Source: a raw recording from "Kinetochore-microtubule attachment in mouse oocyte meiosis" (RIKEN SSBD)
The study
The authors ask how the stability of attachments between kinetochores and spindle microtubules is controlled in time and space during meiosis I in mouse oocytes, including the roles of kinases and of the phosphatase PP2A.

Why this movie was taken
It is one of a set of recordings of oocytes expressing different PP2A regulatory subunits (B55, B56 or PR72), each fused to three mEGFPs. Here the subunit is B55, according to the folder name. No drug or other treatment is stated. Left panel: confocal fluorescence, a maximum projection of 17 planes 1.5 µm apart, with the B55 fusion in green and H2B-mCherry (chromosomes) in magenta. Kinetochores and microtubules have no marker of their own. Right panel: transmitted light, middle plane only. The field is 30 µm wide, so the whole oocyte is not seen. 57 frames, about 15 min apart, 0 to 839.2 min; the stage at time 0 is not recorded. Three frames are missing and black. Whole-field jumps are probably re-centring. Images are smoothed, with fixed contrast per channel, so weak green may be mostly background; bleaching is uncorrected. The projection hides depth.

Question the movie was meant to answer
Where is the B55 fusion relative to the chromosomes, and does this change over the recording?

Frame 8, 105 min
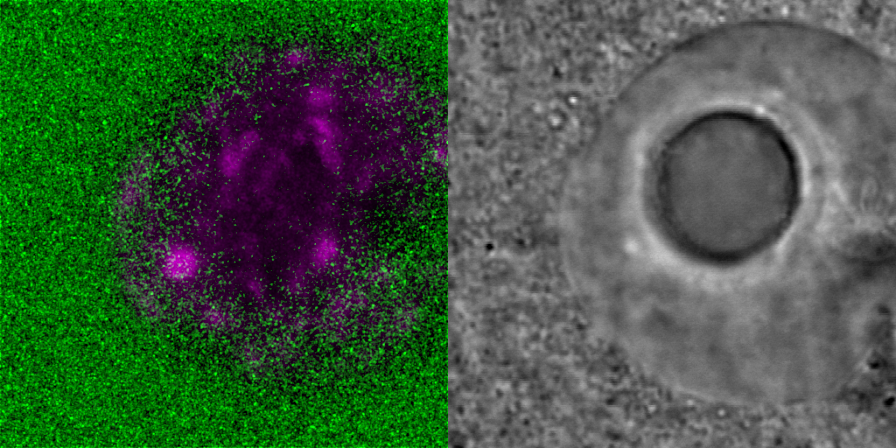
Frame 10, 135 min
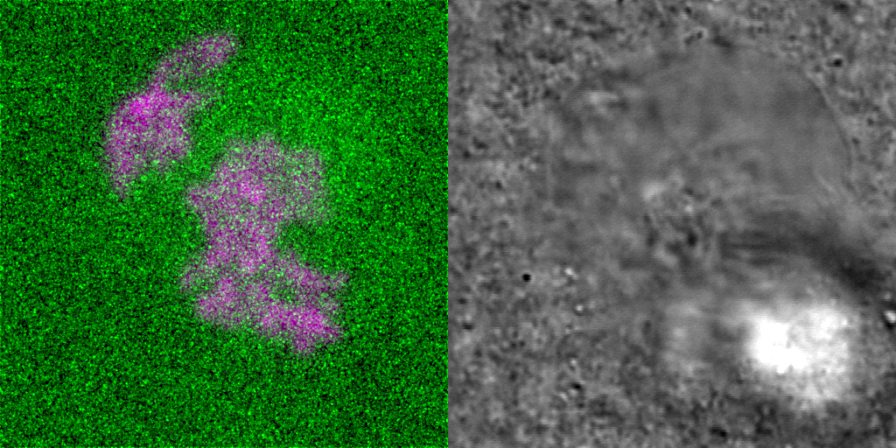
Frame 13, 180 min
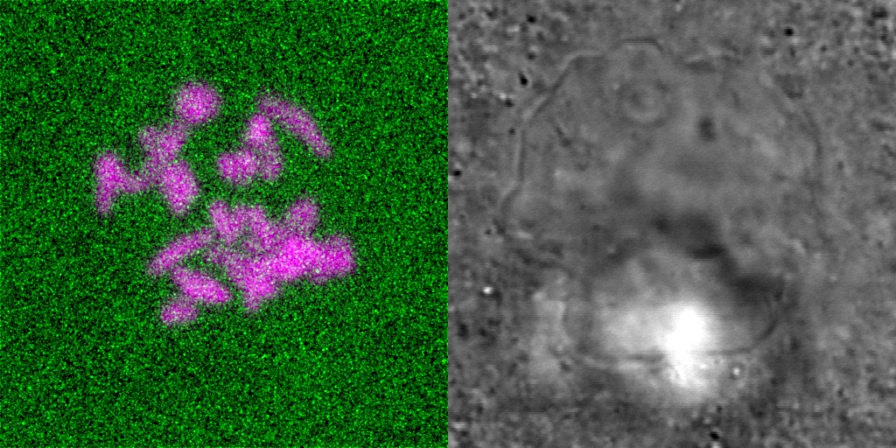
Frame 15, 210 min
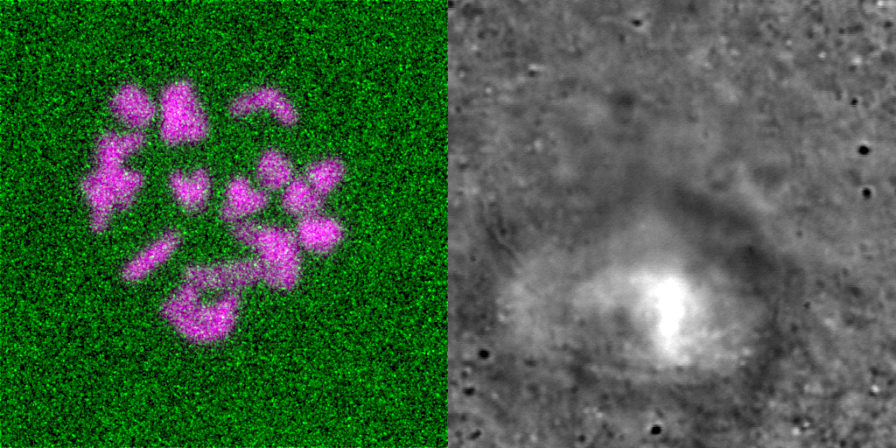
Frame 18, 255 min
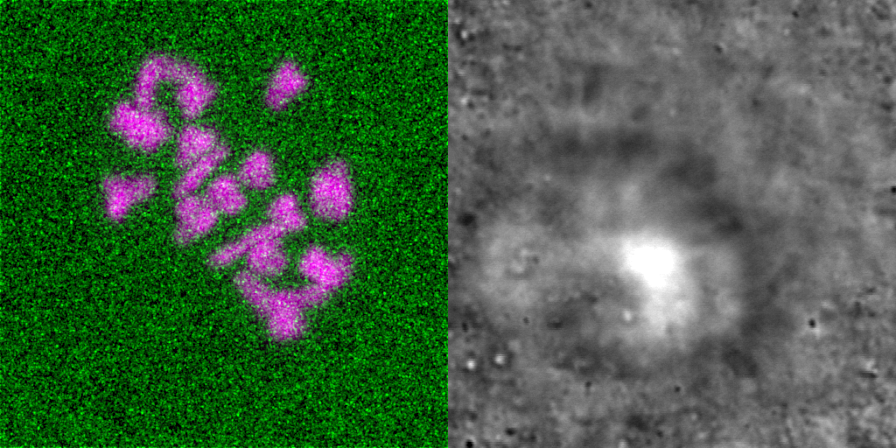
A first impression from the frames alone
B55 briefly overshoots cytoplasmic level in the old nuclear space at envelope breakdown. Seen: B55 is low in the nucleus through 105 min and partly raised at 120 while the envelope and nucleolus look intact. At 135 min it is brightest in the old nuclear space (up to about 1.5 times the surroundings, earlier notes), beside the chromatin and not on it. By 165 min it is even, although a smooth zone bounded by an outline persists. Simple equilibration would stop at cytoplasmic level, and organelle exclusion should have lasted as long as the clear zone. Inference: B55 may transiently bind something released or exposed at breakdown, such as nucleolar or nucleoplasmic components, nascent microtubule organising material or remodelling membrane. Known: PP2A-B55 is thought to be inhibited at M-phase entry, so a gathering just then could be substrate or inhibitor binding rather than activity. The earlier notes report a similar brightening in two other B55 oocytes.

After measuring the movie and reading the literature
Phosphatase subunit briefly brighter in the broken-down nucleus
In one mouse egg cell a fluorescent phosphatase subunit that had been kept out of the nucleus became, in the first image after the nucleus broke down, brighter in the old nuclear space than around it; one egg cell with a sister subunit did the same, so this is more likely passive filling than a special attachment, though the cause was not tested.

The question was whether B55 gathers in the old nucleus when the envelope of a mouse oocyte breaks down. No inert triple-GFP, single planes or binding test is available, so the cause stays untested.

What is seen in the main movie: B55 is kept out through 105 min, leaks in at 120 min while the nucleolus is still visible, and at 135 min is brighter in the smooth, chromatin-poor part of the old nucleus than in granular cytoplasm. The ratio is 1.36 over the smooth zone and 1.46 on the lobe, against at most 1.25 in random discs of later frames. When the best-placed disc is taken in every frame, 135 min still ranks first of 23, but one later frame comes close (1.51 against 1.50). Most of the excess is gone one frame later, but it is not fully even at 165 min: a weak link with smooth texture fades over about an hour. The size is soft. Clipping hides true zero, the maximum projection hides depth, and a drop of cytoplasmic signal at that step allows a focus change. Projection could shape or enlarge the lobe; I think it less likely to have made it.

How far it repeats: of 4 other breakdowns, only the PR72 oocyte shows a lobe confined to the first frame (1.32, first of 24). B55 L12 is high and stays high. B55 L18 and B56 L17 do not stand out once disc choice is matched. So the brief form is clear in 1 of 3 B55 oocytes and in 1 of 2 with other subunits.

The reader's inference of B55 binding is not supported. The premise that equilibration stops at cytoplasmic level fails: in worm oocytes even a synthetic tetrameric GFP becomes more concentrated in the nuclear volume at breakdown, and organelle volume predicts 1.3-1.4-fold. In all 3 B55 oocytes, green at breakdown is higher where texture is low, as organelle exclusion predicts.

Against my reading: the main excess fades while an outlined smooth zone remains. In PR72 the lobe hardly follows texture and partly overlies chromatin, and the zone later becomes depleted, so exclusion alone does not explain that oocyte. Size, charge and membrane effects reported in worm could, but are untested here.

I put passive filling at about 60%, shared transient retention 18%, an optical cause 14%, B55-specific binding 8%. The source paper was not found and the record is silent. What is left as new is a mouse, PP2A-subunit example of a known kind of event. Inert 3xmEGFP filmed each minute in full stacks would settle it.

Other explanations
1) Generic transient retention shared by PP2A complexes, e.g. on released nucleoplasm or membrane (about 18%). For: brevity in main and PR72. Against: no discrete structure labelled; B56 does not stand out. 2) B55-specific binding to a substrate or inhibitor (about 8%). For: only the known meeting of Greatwall targets and B55 around entry. Against: PR72 shows a brief lobe (1 oocyte), B55 L12 is not brief, B55 L18 does not stand out. With one PR72 oocyte this is not excluded. 3) Optical or projection effect (about 14%): depth change between frames 9 and 10, dimming on the side of the bright body below the nucleus, clipping that inflates ratios. Against as whole cause: in main the lobe fits the nuclear outline. Pixel noise: rejected for frame 10.

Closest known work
PMC11222656 (opened), C. elegans oocytes: same - soluble tubulin and tetrameric GFP, kept out before breakdown, become more concentrated in the nuclear volume at breakdown (tubulin 1.2-fold; 1.3-1.4 predicted), explained by organelle exclusion; it cites 1.5- to 2-fold for tubulin in fly and worm mitotic cells, and dextrans. Differs - worm not mouse, not PP2A, and the excess is present through metaphase. Left as new: the same kind of event in mouse oocytes with PP2A subunit fusions, and its brevity in 2 oocytes. PMC9465306 (opened), review: B55 cytoplasmic throughout the cell cycle; no overshoot in the passages read. PMC12495482 (search hit only): ER exclusion from the worm meiotic spindle.

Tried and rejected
An automatic peak-to-border ratio takes the brightest spot and reads about 1.2-1.3 in quiet frames; not used as evidence. Eye-placed discs alone made all 4 breakdowns look raised; the selection-matched test left only main and PR72 as brief, and L12 as sustained. "Only B55 does this" is contradicted by the one PR72 oocyte. "Always brief" is contradicted by B55 L12. Saturation rejected. PP2A activity was not inferred: localisation cannot show it.

